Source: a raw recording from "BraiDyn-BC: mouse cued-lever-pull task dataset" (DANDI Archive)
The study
Wide-field calcium imaging of mouse dorsal cortex over 15 training sessions, in which water-restricted, head-fixed mice learn to pull a lever with the right forelimb within 1 s of a tone and hold it for water. Mice were also imaged at rest and, after training, under anaesthesia with sensory stimulation. The collection relates cortex-wide activity to movement and learning.

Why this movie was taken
One task session among many, not chosen for its content. Awake male VGluT1-Cre::Ai162 mouse, 121 days old, training day 12; GCaMP6s in excitatory neurons, imaged through the intact skull (population signal, not single cells). Left panel: blue-excited fluorescence. Right: blue minus violet dF/F against each pixel's 25th percentile in the clip, -8.7% (black) to +25.3% (white); some blood-flow signal can remain on vessels. Olfactory bulbs top, visual cortex bottom, left hemisphere left. Clip 0-59.4 s, 199 frames, about 0.3 s apart, each averaging 9 raw frames, so faster events are blurred. No scale. Tones (0.2 s) at 3.8 and 38.4 s, both followed by successful pulls; water at 4.3 and 38.6 s. Pull bouts: 4.3-7.5, 9.1-14.8, 15.9-18.1, 20.7-22.5, 24.5-28.1, 31.4-34.4, 38.5-43.0, 44.9-49.1, 50.1-50.5, 51.6-53.9, 56.3-58.6 s. Licking occurs within or near most bouts.

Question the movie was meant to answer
Where and when does cortical activity change, if at all, around tones, pulls, licks, water and body movement?

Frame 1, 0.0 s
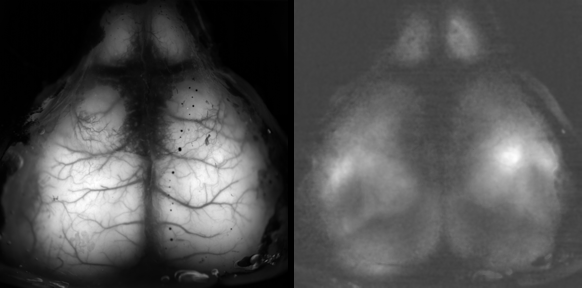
The dorsal cortex of an awake, head-fixed mouse is seen through its intact skull, with GCaMP6s in VGluT1-lineage excitatory neurons reporting calcium summed over many cells and their processes. In mice generally, motor areas at the front, somatosensory areas further back and to the side, retrosplenial cortex along the rear midline and visual cortex at the back exchange signals through long-range and callosal axons. Limb control and touch are largely crossed, so pulling with the right forelimb should engage the left sensorimotor cortex, though movement and licking usually recruit both hemispheres. The session asks how a trained tone, the pull, water and licking reshape this activity.

No tone, scored pull or lick contact has yet occurred, but the cortex is not silent. The strongest population signal, about 24%, is a compact focus in right lateral sensorimotor cortex, probably forelimb or neighbouring somatosensory cortex. Far-lateral, probably face, cortex is also active on both sides (about 15-17%), with a broader, dimmer parietal region on the left. Both olfactory bulbs and visual and retrosplenial cortex are modestly raised (about 5-8%), and medial frontal cortex is weakest at about 3-5%. The asymmetry could reflect left limb, whisker or postural input, or spontaneous activity; one frame cannot decide.

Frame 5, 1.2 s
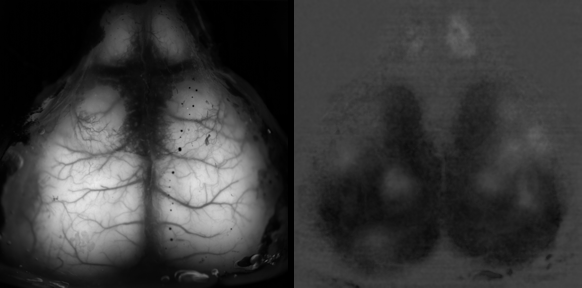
The cortex passes from a local sensorimotor burst into a widespread quiet state, still before any tone or scored pull. The right lateral focus strengthens slightly to 0.3 s, then fades. By 0.6 s paired foci stand out in both hemispheres further back and nearer the midline, sharper on the left, probably hindlimb or trunk somatosensory cortex. They hold at about 10-14% from 0.3 s and emerge because their neighbours decay first, so this is a difference in persistence rather than recruitment from forelimb to hindlimb. The load sensor reads well below its session average over the first 2 s, so a large body movement is unlikely; sustained posture or a spontaneous wave spreading through callosally linked areas could leave this pattern.

From 0.6 to 1.2 s, medial frontal and posterior cortex fall below their 25th-percentile reference, and the olfactory bulbs dim. Weak paired parietal foci and right lateral patches remain. Excitatory firing has probably dropped broadly, leaving calcium to clear and GCaMP6s to unbind over hundreds of milliseconds. Such a dip could be a synchronized low-activity phase of quiet wakefulness; imperfectly corrected blood absorption may deepen it.

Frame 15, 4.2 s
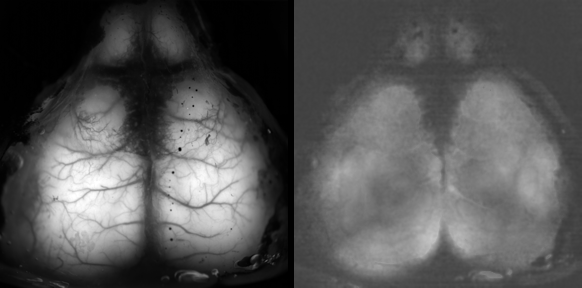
The cortex reaches the bottom of its quiet state and then moves to near-global activation around the tone. The low is deepest at 1.5 s, about 6% below reference averaged over dorsal cortex, and the paired parietal foci are gone by 1.8 s. At 2.7 s both frontal motor areas and lateral, probably whisker, somatosensory patches rise while the presumed hindlimb-trunk areas sink to about -8%. That opposition argues against one uniform dip. It arises while the load sensor is low, so whisking or spontaneous activity suits it better than gross movement. The frontal rise largely fades by 3.3 s.

At 3.6 s, just before the 3.8 s tone, medial frontal and left visual activity rises again, and by 3.9 s frontal motor cortex and both whisker patches are clear while limb areas are still at reference. By 4.2 s, as the first lick contacts and the pull begin, nearly all dorsal cortex and both bulbs are up, most strongly medial posterior (retrosplenial-visual) and lateral sensorimotor cortex. Frontal build-up therefore starts ahead of the tone and leads the limb areas by about 0.3-0.4 s. Tone-evoked arousal, probably through noradrenaline and acetylcholine, may add to pull and lick drive. No left forelimb focus stands out.

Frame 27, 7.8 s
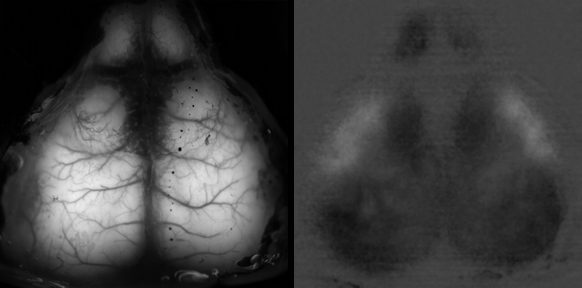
Global activation gives way to an organised movement and reward state, which collapses as the pull ends. At 4.8 s, just after water, medial frontal cortex is already falling, while both limb sensorimotor areas and far-lateral, probably face, patches stand out; the patches are strongest during the recorded licking (4.2-5.6 s) and then decline. The presumed forelimb focus is stronger on the right, ipsilateral to the pulling limb, so bracing with the left forelimb or bilateral posture may contribute.

Through 5.4-6.6 s, paired limb-trunk areas stay active, probably with ongoing proprioceptive and motor input, and strengthen again at 6.6 s. Posterolateral patches, probably barrel cortex, fall from active to about reference, more on the left; less whisker input or local inhibition could explain this, with delayed blood absorption contributing. The bulbs remain raised until 6.9 s.

Anterolateral cortex, near reference as licking ends, rises from 6.3 s to about 10% at 6.9 s. By 7.8 s, after the pull, limb areas and bulbs have dropped, leaving anterolateral strips. No lick contact occurs in this period, so spout licking does not explain them; swallowing, jaw movement or a late motor phase of the pull are possible. Their persistence suggests a drive separable from the limb network.

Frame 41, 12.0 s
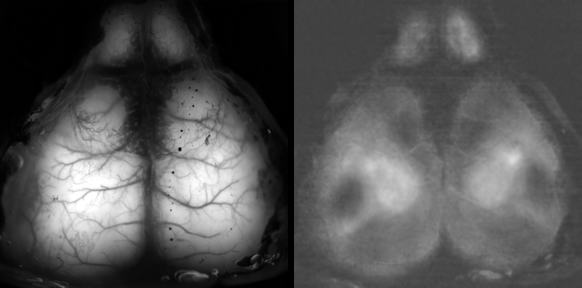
The cortex enters a second movement state, this time without a tone, so neither cue nor reward is needed to recruit the limb network. By 8.4 s the anterolateral strips have faded and most cortex is low. At 9.0 s, about 0.1 s before the scored pull, a left forelimb-sensorimotor focus (about 4%) is the clearest recovery while the right hemisphere stays low, as expected for crossed control; frontal cortex rises broadly only at 9.3 s, together with the limb areas. By 9.9 s both hemispheres carry bands spanning presumed forelimb to hindlimb-trunk cortex, probably mixing motor output, proprioception and posture, and far-lateral face foci stay near 10-13% through the recorded licking (9.5-11.4 s).

Frontal activity falls by 10.5 s and is weak at 11.4 s, while limb areas persist. A renewed broad rise at 12.0 s suggests another movement or arousal burst within the bout. The bulbs follow cortex, rising clearly by 10.5 s, perhaps with sniffing.

Presumed barrel cortex again falls from active to about reference, first on the left, then the right, while its surroundings stay active. Repetition makes this movement-linked; inhibition, adaptation or delayed blood absorption could explain it. The midline vessels at 9.3-9.9 s reflect blood or brain motion, not neuronal firing.

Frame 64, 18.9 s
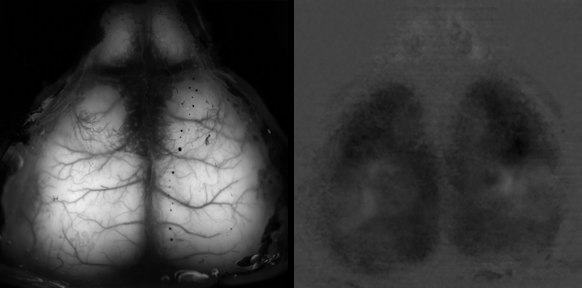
The cortex cycles through movement-linked states, then falls into another broad low. Late in the long pull, anterolateral frontal strips build from 7% at 12.0 s to 14% at 13.2 s, while posterior cortex and bulbs drop, and peak at 22-24% at 13.5-13.8 s. Brief lick contacts (13.6-14.0 s) coincide with the peak but begin well after the build-up, so orofacial or limb motor preparation may contribute more than licking itself. By 14.4 s the bulbs and posterior cortex recover, so these networks can change separately within one bout.

After release, limb activity is weak at 15.6 s, but right visual cortex rises just before the next pull and the left is also active by 16.5 s. Eye movement, arousal or spontaneous activity could drive this. The uncued pull re-engages both limb areas without a frontal lead; activity is broadest at 16.8-17.1 s, with far-lateral face foci up during licking (16.1-16.8 s). Left presumed barrel cortex again goes from active to low, strengthening the movement link.

By 18.9 s, 0.8 s after release, most cortex is below reference, especially frontally; only faint lateral parietal patches remain. Without anterolateral strips this time, pull offset alone does not explain them. Reduced excitation probably dominates, with residual blood absorption possibly deepening the dip.

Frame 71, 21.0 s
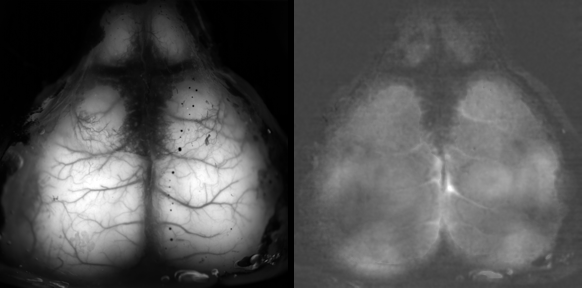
The cortex first sinks further, then rebuilds activity in sequence before an uncued pull. The low reported at 18.9 s had not bottomed out: by 19.5 s both lateral sensorimotor cortices and left presumed limb cortex are deeper still, as excitatory firing stays low and calcium continues to clear.

At 19.8 s, about 0.9 s before the scored pull, medial frontal and lateral visual cortex begin to recover. By 20.4 s frontal motor, midline, visual and probably whisker cortex are up, while a band of limb and anterolateral sensorimotor cortex stays low. That lead fits self-initiated preparation, arousal or whisking. The frontal-whisker pattern at 2.7 s was similar but no pull immediately followed, so it is not a pull command by itself.

Limb areas join around pull onset, sooner and more strongly on the right, again ipsilateral, and by 21.0 s activation is near-global. The bulbs dip at 20.4 s and rise last. Bright midline vessels reflect blood or brain motion.

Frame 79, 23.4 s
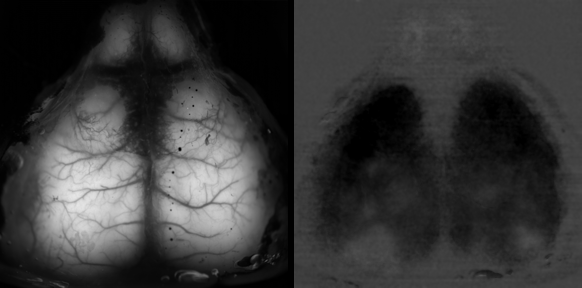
The cortex narrows from near-global activation to a limb-dominated state, then shuts down after release. By 21.3 s paired limb-trunk areas stand out, stronger on the right; they stay high to 22.5 s, probably sustained by motor output, proprioception and posture. Medial frontal cortex, which led the build-up, is already fading by 21.9 s and low by 22.5 s, as the pull ends. This suggests frontal excitation is tied more to initiation than to holding. Left presumed barrel cortex again turns low beside active limb cortex, while the bulbs strengthen late, clearest around 22.2 s, perhaps with sniffing.

By 23.1 s, 0.6 s after release, limb activity and the bulbs have collapsed; paired lateral visual patches outlast them, so visual cortex is partly separable. By 23.4 s frontal and left anterolateral cortex are deeply below reference, without the anterolateral strips that followed the first pull. Such a rapid fall probably means firing dropped abruptly, with delayed blood absorption possibly exaggerating the undershoot. This second deep post-pull low strengthens the link to movement offset.

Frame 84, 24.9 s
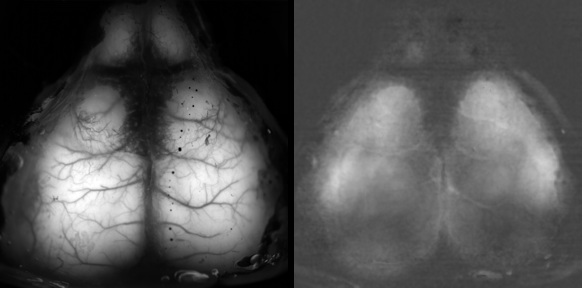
The cortex bottoms out and then rebuilds for another uncued pull, again with frontal and probably whisker cortex leading the limb areas. The visual patches are lost by 23.7 s, and nearly all dorsal cortex stays deeply low through 24.0 s. At 24.3 s, just before the scored onset at 24.5 s, medial frontal cortex and a left presumed barrel patch recover first, while anterolateral sensorimotor cortex remains low.

By 24.6 s both frontal motor areas and lateral whisker patches are strongly active; limb-trunk cortex joins by 24.9 s. The repeated order supports frontal involvement in initiation, perhaps with whisking and arousal, although the lead is shorter than before the previous pull and averaging blurs it. Visual cortex rises late and weakly, so its earlier lead is not required.

This time the left limb area recovers ahead of the right, as expected for crossed control; the ipsilateral lead is therefore not fixed, and posture may set it. The bulbs stay weak, again lagging cortex.

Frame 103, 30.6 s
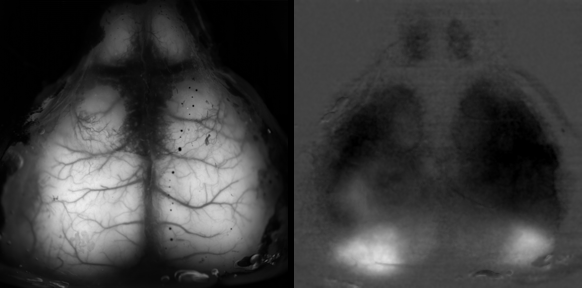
The cortex runs through the usual pull sequence, but the shutdown comes late and spares visual cortex. From 25.2 to 26.4 s the strongest excitation, up to 25%, is a left far-lateral, probably mouth-face, focus with a weaker right partner, matching the recorded licking (24.8-26.4 s). By 25.8 s both limb areas are up with a sharp right presumed forelimb focus and strong bulbs, while anterior frontal cortex declines. Presumed barrel cortex then dims on both sides by 26.7-27.3 s inside active surroundings. At 27.6 s a compact focus dominates left presumed hindlimb-trunk cortex, perhaps reporting a right-sided postural adjustment.

Limb areas outlast the 28.1 s release, still active at 28.8 s while frontal cortex is low, and stronger on the left at 29.7 s. The load sensor stays near its session average over 28-30 s, so continued body movement could sustain them, and deep lows are not tied strictly to pull offset.

By 30.6 s frontal and sensorimotor cortex and bulbs have collapsed, yet both visual cortices are strongly active, more extensively on the left. Eye movement, visual input or spontaneous activity could drive this; such opposition argues against simple global arousal or a uniform blood artefact.

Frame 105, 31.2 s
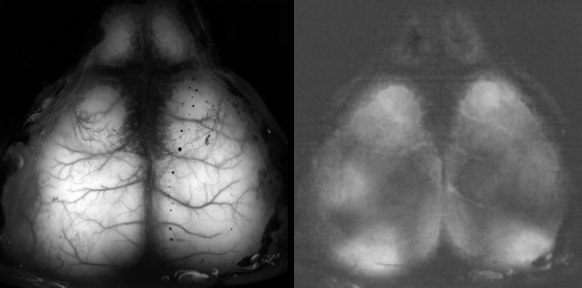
The cortex rebuilds from its deep low in the frontal-first order seen before the last two uncued pulls. By 30.9 s, about 0.5 s before the scored onset at 31.4 s, paired foci rise in frontal motor cortex, with a weaker left presumed barrel patch, while limb and right lateral sensorimotor cortex stay below reference. By 31.2 s frontal activity has spread medially and backward, the left barrel patch is stronger and medial posterior (retrosplenial) cortex has risen. Limb-trunk cortex has climbed out of its trough but remains the weakest part of the dorsal map.

A third repeat strengthens the case that frontal excitation precedes self-initiated pulls, probably reflecting preparation; whisking, arousal or unscored early movement could contribute. Limb areas may lag because they await motor drive and proprioceptive feedback.

Visual cortex stays high throughout, so its activity spans the low and the rebuild, with a source at least partly separate from frontal drive. The bulbs again lag, only starting to recover.

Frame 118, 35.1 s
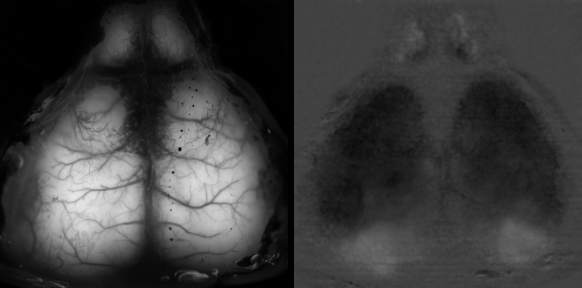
The cortex hands excitation from frontal to limb areas, then shuts down again after release. By 31.8 s, just after pull onset, both limb-trunk areas and a right presumed forelimb focus are up, while frontal, retrosplenial and visual activity has dropped. The ipsilateral forelimb focus is prominent again, so bracing or posture remains likely.

At 33.0 s, mid-pull, a brief surge crosses both hemispheres, with intense paired foci in far lateral sensorimotor cortex, strongest on the left. These are probably face or mouth areas driven by an orofacial movement such as licking, and they have largely faded by 33.9 s. Left presumed barrel cortex was already low behind this focus by 32.4 s, and both sides are low by 34.5 s.

The bulbs peak around 34.5 s as cortex declines, so they are not simply following cortical arousal; sniffing is one possibility. By 35.1 s, 0.7 s after release, frontal and sensorimotor cortex are deeply low, while paired visual patches persist weakly, as after two earlier pulls.

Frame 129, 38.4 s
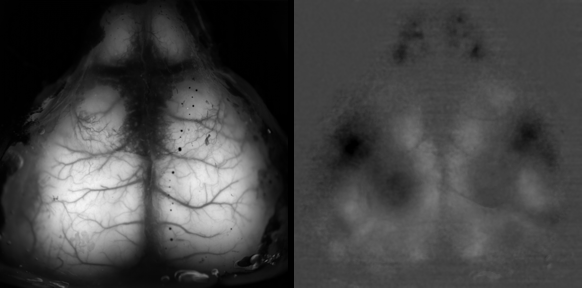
The cortex stays in a between-pull state, reaching another deep low and then rebuilding frontal activity without immediately recruiting the limb areas. Retrosplenial and visual cortex are raised at 35.7 s, but fade as sensorimotor cortex bottoms out at 36.3 s. This low comes almost 2 s after release, so it is not just a brief aftereffect of pull offset.

By 37.2 s both frontal motor areas, the midline strip and probable whisker patches are up, while limb and anterolateral sensorimotor cortex stay low. No pull follows for 1.3 s, and the frontal signal shrinks to medial foci by 37.8 s, with a left whisker patch beside them. As at 2.7 s, this pattern does not commit the animal to pull. The load sensor is at its lowest here (0.1 of the session average), so gross body movement is not the source; arousal, whisking or withheld preparation could be.

At 38.4 s, around tone onset, medial frontal, retrosplenial and both whisker patches stay slightly up while the bulbs are low, but GCaMP6s has had little time to report the tone. Because the pull starts only about 0.1 s later, it may already have been under way internally rather than triggered by the tone.

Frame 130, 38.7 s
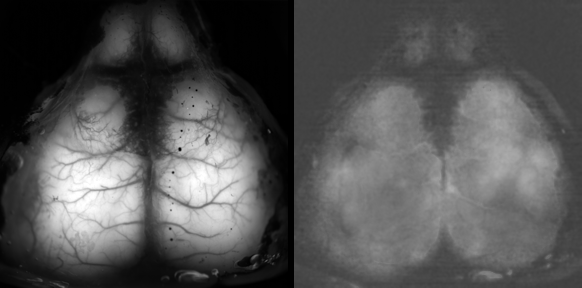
The cortex jumps from its patchy between-pull state to near-global activation within about 0.3 s, as tone, pull, water and the first lick contact arrive almost together. The lows in anterolateral sensorimotor and left limb cortex are erased, and frontal, limb, retrosplenial and visual areas all rise. Right frontal and lateral sensorimotor cortex, including probable whisker and forelimb areas, is strongest, again ipsilateral to the pulling limb; posture, whisking or left-limb bracing could explain that.

The bulbs move only from slightly below to slightly above reference, far less than cortex. As on the first cued trial, broad recruitment follows medial frontal activity that was already present while limb areas were low, so the order resembles uncued pulls that built up from frontal cortex. Tone-evoked arousal and sensory input, probably with neuromodulator release, could add to the motor drive, but the averaging cannot separate cue, pull and reward. The brightened midline vessels probably reflect blood or brain motion.

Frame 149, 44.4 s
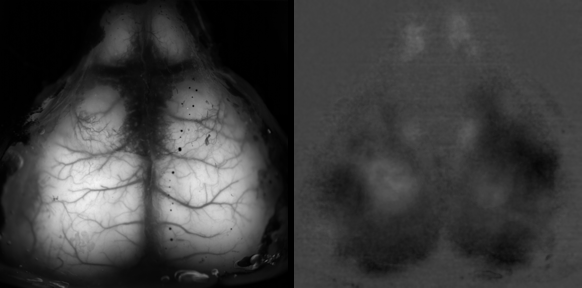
The cortex settles from global activation into a sustained limb state for the rewarded pull, then shuts down after release. At 39.6 s both limb areas and far-lateral face patches dominate, with the right presumed forelimb focus strongest; the face patches accompany recorded licking (38.7-40.8 s). By 40.8-41.4 s the peak has moved to left presumed hindlimb-trunk cortex, which holds near 25%, so early ipsilateral bracing may give way to right-sided postural load. Presumed barrel cortex dims to a few percent, clearest on the left, while the bulbs rise from 39.9 s and are strong by 41.4 s.

Anterolateral strips build from 41.4 s, after the licking, and at 43.5 s, 0.5 s after release, they persist with limb areas, more on the left, while medial frontal cortex is low. A single lick contact (42.1 s) falls in this period, so the strips again outlast licking rather than track it; swallowing, jaw movement or late postural drive could underlie them.

By 44.4 s activity has collapsed. Visual cortex is now deeply low, so its persistence after release is not a rule. Small paired medial frontal foci stand out about 0.5 s before the next pull, probably early preparation.

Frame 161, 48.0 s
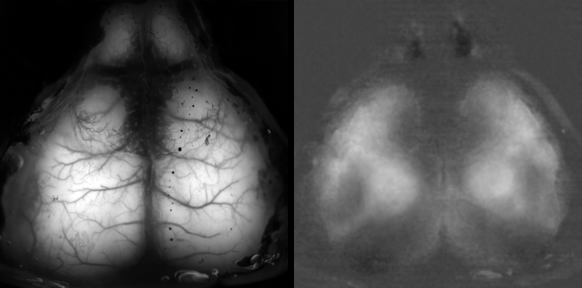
The cortex turns its medial frontal foci into another uncued pull and then holds a long movement state. At 45.0 s, about 0.1 s after onset, frontal, limb and retrosplenial cortex are broadly up, so near-global recruitment does not need a tone; the left limb areas are ahead of the right, as expected for crossed control. By 45.6 s paired far-lateral foci, probably face areas, stand out with recorded licking (45.0-45.7 s), and a right forelimb-to-hindlimb band has become the stronger side. Activity then concentrates into matching hindlimb-trunk foci by 46.2 s, as medial frontal cortex falls back, and these persist to 48.0 s, probably sustained by posture and proprioception.

Presumed barrel cortex falls to about reference on the left by 46.2 s, then the right by 46.5-46.8 s, the familiar order. Anterolateral strips rise once the licking has stopped and hold near 10% from 46.5 to 47.7 s with no lick contact and no water, so neither reward nor spout licking is their main driver; they strengthen further at 48.0 s as licking resumes. The bulbs peak near 46.2 s but fall partly below reference by 48.0 s while sensorimotor cortex stays strongly active, supporting a separate drive, perhaps a change in sniffing.

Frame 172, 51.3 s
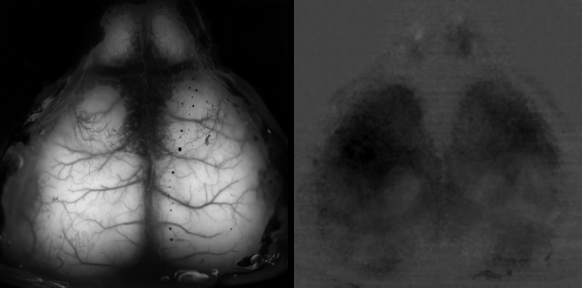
The cortex broadens its limb state late in the pull, shifts excitation backward after release, then shuts down. At 48.6 s frontal, retrosplenial and visual cortex join the hindlimb-trunk foci. At 48.9 s, just before release and at the end of recorded licking (48.0-48.9 s), far-lateral, probably face, areas peak at 20-25%, strongest on the left, alongside a right presumed forelimb focus, which suits licking with a postural change. They are already declining at 49.2 s.

By 49.8 s frontal cortex has fallen to about reference, but hindlimb-trunk foci, visual cortex and a band behind presumed barrel cortex, perhaps parietal-lateral association cortex, remain active. The brief 50.1-50.5 s pull passes through this fading pattern without an evident frontal rise. Frontal build-up therefore does not precede every scored pull; with the load sensor low over 50-52 s, this one may be residual lever movement rather than a newly initiated action.

At 51.3 s nearly all dorsal cortex is low, deepest in left anterolateral sensorimotor cortex, and no frontal lead is visible 0.3 s before the next pull. The bulbs reach their low near 50.1 s and partly recover as cortex collapses, again dissociating the two.

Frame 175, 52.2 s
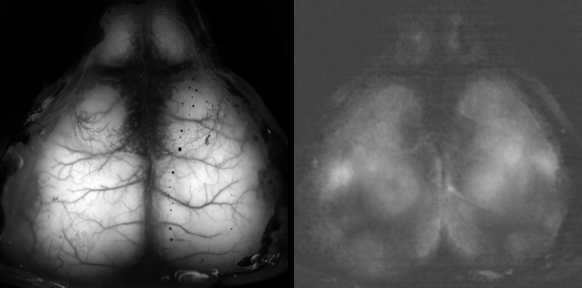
The cortex swings from its deep low into another uncued pull, this time without a clear frontal lead. At 51.6 s, around the scored onset, paired hindlimb-trunk foci stand out alongside only faint frontal patches, while anterolateral sensorimotor cortex, especially on the left, is still low. Limb cortex was already the least suppressed part of the left sensorimotor map at 51.3 s, so it may be resuming the previous movement, with proprioception or posture driving it, rather than starting the pull.

By 51.9 s both hemispheres are broadly active, and by 52.2 s right forelimb-to-hindlimb cortex and compact far-lateral, probably face, foci are strongest. The right-sided limb bias again suggests bracing or posture, while licking could drive the face areas. Frontal activity is mainly lateral; a strip beside the midline stays near reference. Left presumed barrel cortex is already dim behind the face focus.

Retrosplenial cortex and the bulbs rise with this recruitment. The sharp midline vessels reflect blood or brain motion.

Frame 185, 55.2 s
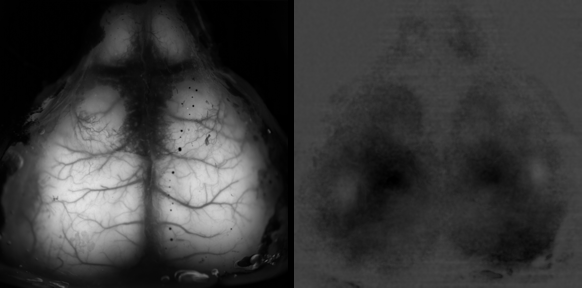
The cortex runs through the pull, then shuts down region by region, with visual cortex falling before limb cortex. The paired face foci peak at 52.5 s, as licking (51.7-52.7 s) ends, and the right forelimb focus at 52.8 s. By 53.1 s the face foci are fading, the limb areas remain strong and the bulbs have risen sharply, again late in the bout. By 53.7 s medial frontal and right visual cortex are low while limb areas, bulbs and anterolateral strips stay active.

At 54.3 s, 0.4 s after release, both visual cortices are deeply suppressed. The strips strengthen after licking ends and outlast limb activity to 54.6 s, almost 2 s after the last contact, so they are not driven by licking at the spout; swallowing or other mouth or postural movement remains possible.

By 55.2 s limb cortex is lowest, at about -5%, and the presumed barrel patches, far below limb cortex during the pull, now stand out above it, close to reference on both sides. This reversal suggests whisker and limb networks alternate, through changed whisker input or release from inhibition, though delayed blood absorption could contribute. Frontal cortex stays low, so whisker recovery can occur without it.

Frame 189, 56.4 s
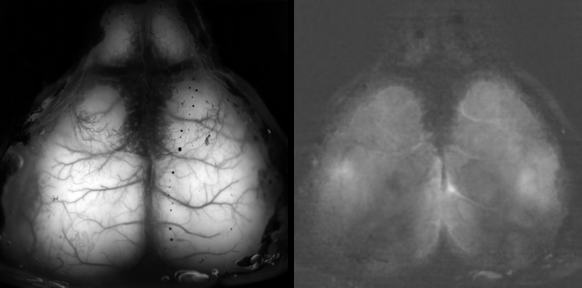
The cortex rebuilds for another uncued pull in the frontal-first order that was missing before the previous two bouts. The limb low had not bottomed out at 55.2 s: by 55.5 s it is deeper and extends into anterolateral sensorimotor cortex, while faint paired medial frontal foci appear about 0.8 s before the scored onset at 56.3 s. Those foci and both presumed barrel patches are clear by 55.8 s. Frontal excitation spreads forward and laterally by 56.1 s as retrosplenial cortex rises, all while limb cortex remains suppressed.

The barrel patches had recovered to about reference just before the frontal foci emerged, so whisking or arousal may open this sequence, with motor preparation building on it. Limb cortex recovers only by 56.4 s, around pull onset, and its left hindlimb-trunk core remains dim, which suits recruitment by motor drive and proprioceptive feedback. Visual cortex contributes little, and the bulbs lag again. The bright midline vessels reflect blood or brain motion.

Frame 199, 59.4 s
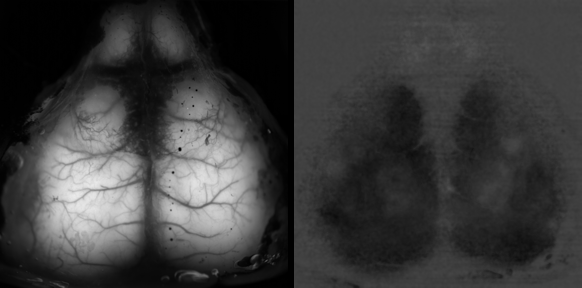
The cortex completes the usual sequence, passing excitation from frontal cortex to face and limb areas, but begins shutting down before the scored release. By 57.0 s frontal activity has faded while a left far-lateral, probably face, focus, coinciding with recorded licking (56.5-57.0 s), and a right forelimb-to-hindlimb band stand out. The left hindlimb-trunk area is active around a dim core, which fills to give matched bilateral foci by 57.9 s, perhaps as posture and proprioceptive feedback build. Left presumed barrel cortex is again dim beside them by 57.3 s, though still a few percent above reference, with the right weaker by 57.9 s, when the bulbs peak.

By 58.2 s, 0.4 s before release, limb-trunk signal has already dropped from 16 to 10%, and by 58.5 s it is nearly gone and medial frontal cortex is low. Excitatory drive has therefore probably been withdrawn while the lever is still held, so release itself need not trigger shutdown. Weak anterolateral strips, limb foci and bulbs linger at 58.8 s. By 59.4 s frontal, left lateral and visual cortex are low, limb areas slightly less so, with no frontal rebuild yet.

